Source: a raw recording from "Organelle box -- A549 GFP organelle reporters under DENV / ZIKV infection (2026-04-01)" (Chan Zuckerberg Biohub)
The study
Live human lung adenocarcinoma cells (A549), each well carrying one GFP-tagged organelle marker (SEC61B, TOMM20, EEA1 or CLTA), were imaged in 3D every 6 h on a spinning-disk confocal, either uninfected or infected with Dengue or Zika virus, to collect organelle images over time.

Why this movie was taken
It is one of 18 uninfected control fields with the SEC61B marker (wells A1 and A2; this one is A1), for comparison with Dengue (A3, A4) and Zika (A5, A6) fields. Nobody chose it for what it shows. Left: GFP-SEC61B, marking endoplasmic reticulum, as the archive's maximum projection, which may not span the whole cell depth; shown at gamma 0.7 with fixed contrast, and the brightest parts can saturate. Right: label-free phase of the same field, one plane, reconstructed from brightfield. Four frames only, at 0, 6, 12 and 18 h after the first; 0.352 µm per pixel in the caption. No virus was added to this well; in infected wells filming began a few hours after virus was added. Cells can move, divide or detach unseen between frames. No correction for bleaching, drift or focus was added. Fields of one well may overlap.

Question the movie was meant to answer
Without virus, do the cells' number, shape and spread, and the brightness and distribution of the ER marker, change over 18 h, and if so how?

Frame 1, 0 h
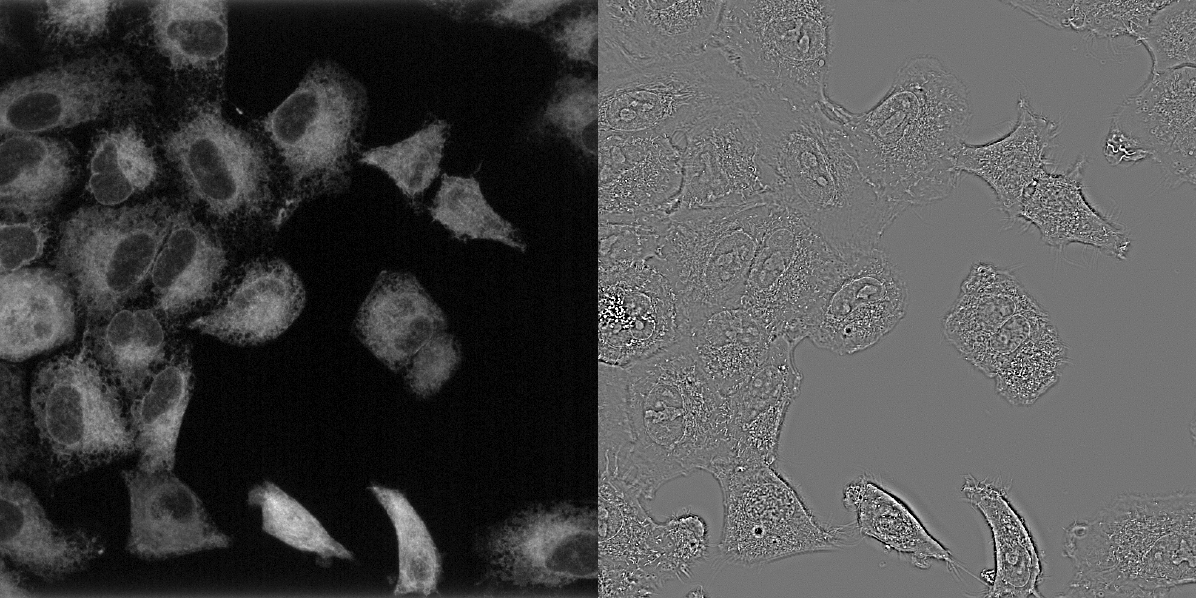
These A549 cells carry GFP on SEC61B, a small tail-anchored subunit of the Sec61 translocon, the channel through which new secretory and membrane proteins enter the endoplasmic reticulum (ER). The nuclear envelope is continuous with the ER, so the marker outlines each nucleus, fills the dense perinuclear ER and thins into a lacy peripheral network, while the nuclear interior stays dark. Dengue and Zika viruses are known to build their replication sites from ER membrane (PMC8041242); this virus-free well shows how far growth, crowding and movement alone alter that organelle over 18 h.

The culture is subconfluent: cells adhere in a broad, flattened sheet on one side, while singles and pairs occupy the open substrate, about a third of the field. Their ER looks intact, with crisp nuclear rims and open peripheral meshwork in the spread cells. Two slender, isolated cells are among the brightest, probably because a narrower, thicker body stacks more ER into the projection, though higher reporter expression could also explain it. Most clear nuclei are smooth ovals, but a few are cleft. Two touching pairs stand out from the sheet, the angular one just reaching its edge; they might be recent sisters, but one frame cannot show division. The larger member of the isolated central pair holds two apposed, overlapping nuclear outlines in phase, so it is probably binucleate already. A small refractile clump in phase, with little ER signal, may be a dying cell or its remains.

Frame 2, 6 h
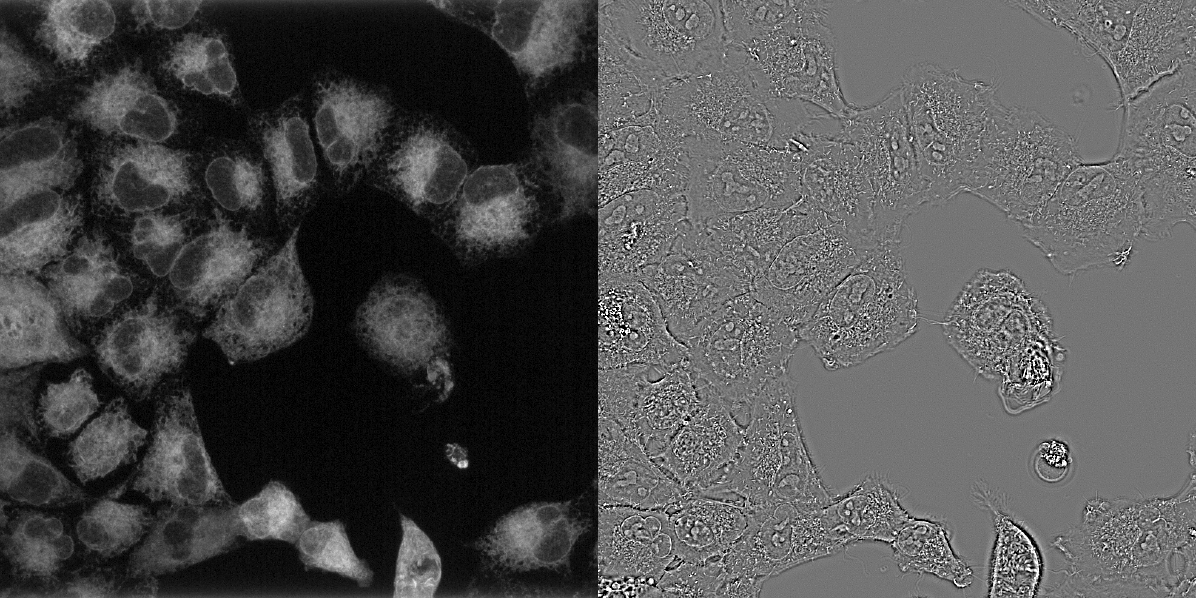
Without virus, the culture is closing up its open ground and probably dividing. The angular pair beside the sheet is most likely the two cells that have now flattened and exposed their nuclei, completing a chain that links the sheet to cells on the far side of the gap. Spreading thins the cell body, which would explain the fainter, lacier ER at their margins without any loss of SEC61B.

Two compact, similar neighbours within the sheet, with jagged ER borders and poorly cleared nuclei, look like recent sisters. Two small bright cells lie where one bright slender cell was, so it may have divided too, its daughters sharing its high signal.

Death also occurs: the smaller member of the isolated central pair appears collapsed into refractile, ER-positive remnants, and a detached, blebbed body nearby suggests apoptosis, though its origin is unseen. Elsewhere nuclear rims and ER meshwork persist, so this turnover looks like ordinary culture behaviour.

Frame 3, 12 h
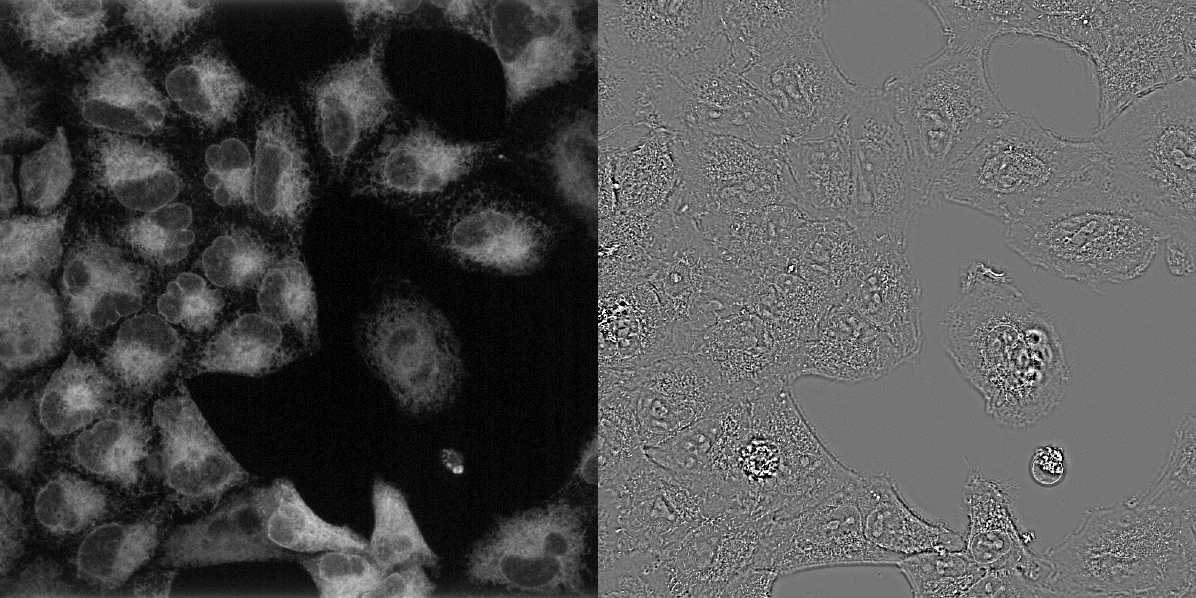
The uninfected culture keeps growing denser and knitting its open ground into enclosed gaps. Cells at the top now bridge the sheet to those across the gap, splitting it into two smooth-rimmed holes, and the bright cells at the bottom have joined the slender one. Their concave free edges probably reflect actin cables pulled taut between anchored cells, as other epithelia use at concave gap edges (PMC12527913).

Two smaller cells sit where one large cell held the sheet's margin: perhaps daughters, though inward neighbours could have moved up. At the sheet's outer left edge, where large cells with big clear nuclei lay, two compact neighbours with even ER and poorly cleared nuclei now face each other across a narrow cleft, probably another recent pair. The jagged pair now has large, clearly rimmed nuclei, supporting the recent-sisters reading. Dense ER lies to one side of many nuclei, probably gathered by microtubules near the centrosome, and nuclear lobing is common here without virus.

The isolated central cell has flattened into sparser ER, while refractile vacuoles now overlie it, partly hiding its second nucleus, and the ER-positive remnants are gone; it may have engulfed its dead neighbour. A margin cell by the bright group has also gained a refractile cluster, perhaps ingested debris or its own vesicles. SEC61B brightness otherwise shows no general shift.

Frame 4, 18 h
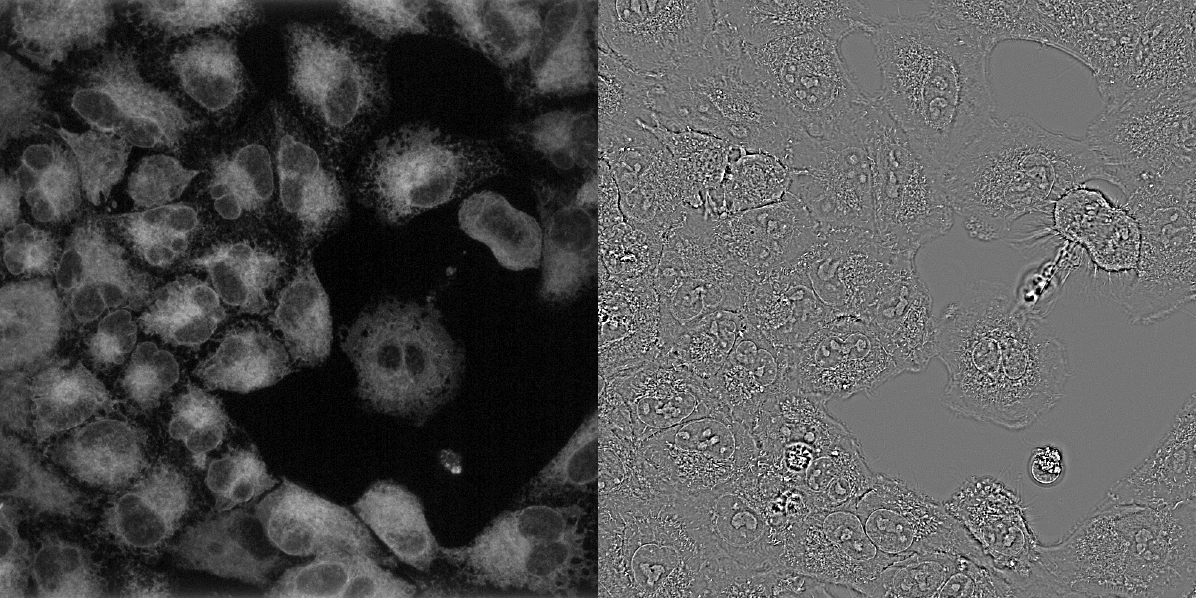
The uninfected culture is still filling its open ground, but unevenly: the upper gap nearer the sheet has almost closed and the bottom one has gone, while the smooth-rimmed gap beyond has kept its size, about 800 µm². The sheet's edge now nearly reaches the central cell. Division probably contributes. Where one large cell lay at the left of the sheet, two compact neighbours now show even ER and poorly cleared nuclei, so they are likely recent sisters. At the lower margin two smaller cells likewise replace the large one, with two refractile clusters beside them instead of one; it may have divided too.

Across the gap, a spread cell has contracted to roughly half its area, trailing retraction fibres and opening a crescent beside its neighbour. It has lost both its lacy margin and its bright perinuclear ER cluster; SEC61B is now spread evenly through a compact, smooth-edged body. It may be rounding for mitosis or pulling in its edge; its nuclear region is still visible, but its rim is less distinct.

The central cell has lost its refractile vacuoles, and its two nuclei are plain again, as at 0 h, so it has probably been binucleate throughout. Refractile material now lies between it and the contracted cell, which weakens my engulfment reading: the debris may only have rested on top.

SEC61B shows no general brightening or collapse; lobed nuclei persist throughout.

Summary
SEC61B, a translocon subunit, reports an ER continuous with each nuclear envelope, dense around the nucleus and lacy at the margin. A cell's shape redistributes it: spreading opens the peripheral meshwork, while the one cell that contracted lost both its lacy margin and its bright perinuclear cluster and became evenly filled.

At 0 h a sheet of A549 cells faced open ground dotted with singles and pairs. By 6 h a chain of cells bridged the gap, compact look-alike neighbours suggested division, and one member of the central pair had collapsed, with an apoptosis-like body nearby. By 12 h bridging cells enclosed smooth-rimmed gaps; by 18 h one upper gap had nearly closed and the bottom one was gone, but the other upper gap had not shrunk. The sheet almost reached the central cell, and a spread cell across the gap had contracted onto retraction fibres.

Compact pairs appeared at 6, 12 and 18 h. The 18 h pair occupies the place of a large cell no longer seen, so division is likelier than inward movement of the 12 h pair, though that is not excluded. No division was caught in progress.

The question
Partly answered. Number rises: by a hand count including cut-off cells, from about 29 at 0 h to about 47 at 18 h, give or take a few. Division probably contributes, but migration into the field could too. Cells pack more tightly within the sheet while those at its edge spread, and open ground falls from about 36% of the field to 27%, 20% and 13%; occasional death does not stop this. SEC61B shows no general brightening, fading or collapse: the whole-field signal rises because more ground is covered, while the brightest cell-covered areas do not brighten. Its distribution does shift: from 6 h, dense ER more often sits to one side of the nucleus, with meshwork retained. One field, projected ER and four time points cannot give rates or total marker.

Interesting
1. Lobed nuclei become commoner. Most clear ones are smooth ovals at 0 h, whereas many are cleft or multilobed from 6 h, often beside dense ER. Other uninfected fields also contain lobed nuclei, some from 0 h, and the rise is not obvious in another field of this well. A Dengue field at 18 h shows multilobed nuclei wrapped around very bright compact ER, so lobing alone cannot mark infection. Crowding, or ER and centrosome pressing on the nucleus, could indent it; errors in mitosis or a different sampled depth are alternatives. Moderately sure of the change here, unsure of cause. Test: DNA, lamin and centrosome labels in 3D at controlled densities.

2. The central cell is probably binucleate from the start. Phase shows two apposed nuclear outlines at 0 and 6 h, while its neighbour was first separate and then collapsing, and again at 18 h. Fusion with that neighbour therefore cannot explain them; earlier failed cytokinesis or fusion could, and one deeply cleft nucleus is not wholly excluded. Moderate confidence. Test: nuclear and membrane reporters imaged every few minutes.

3. SEC61B level seems to be an individual trait. A dim cell at the bottom of the sheet apparently stays dim from 0 to 18 h beside brighter neighbours, and other uninfected fields hold still dimmer cells that stay so, perhaps through stable expression differences. Moderate confidence, since identity is inferred and thickness matters. Test: lineage tracking with volume-normalised GFP.

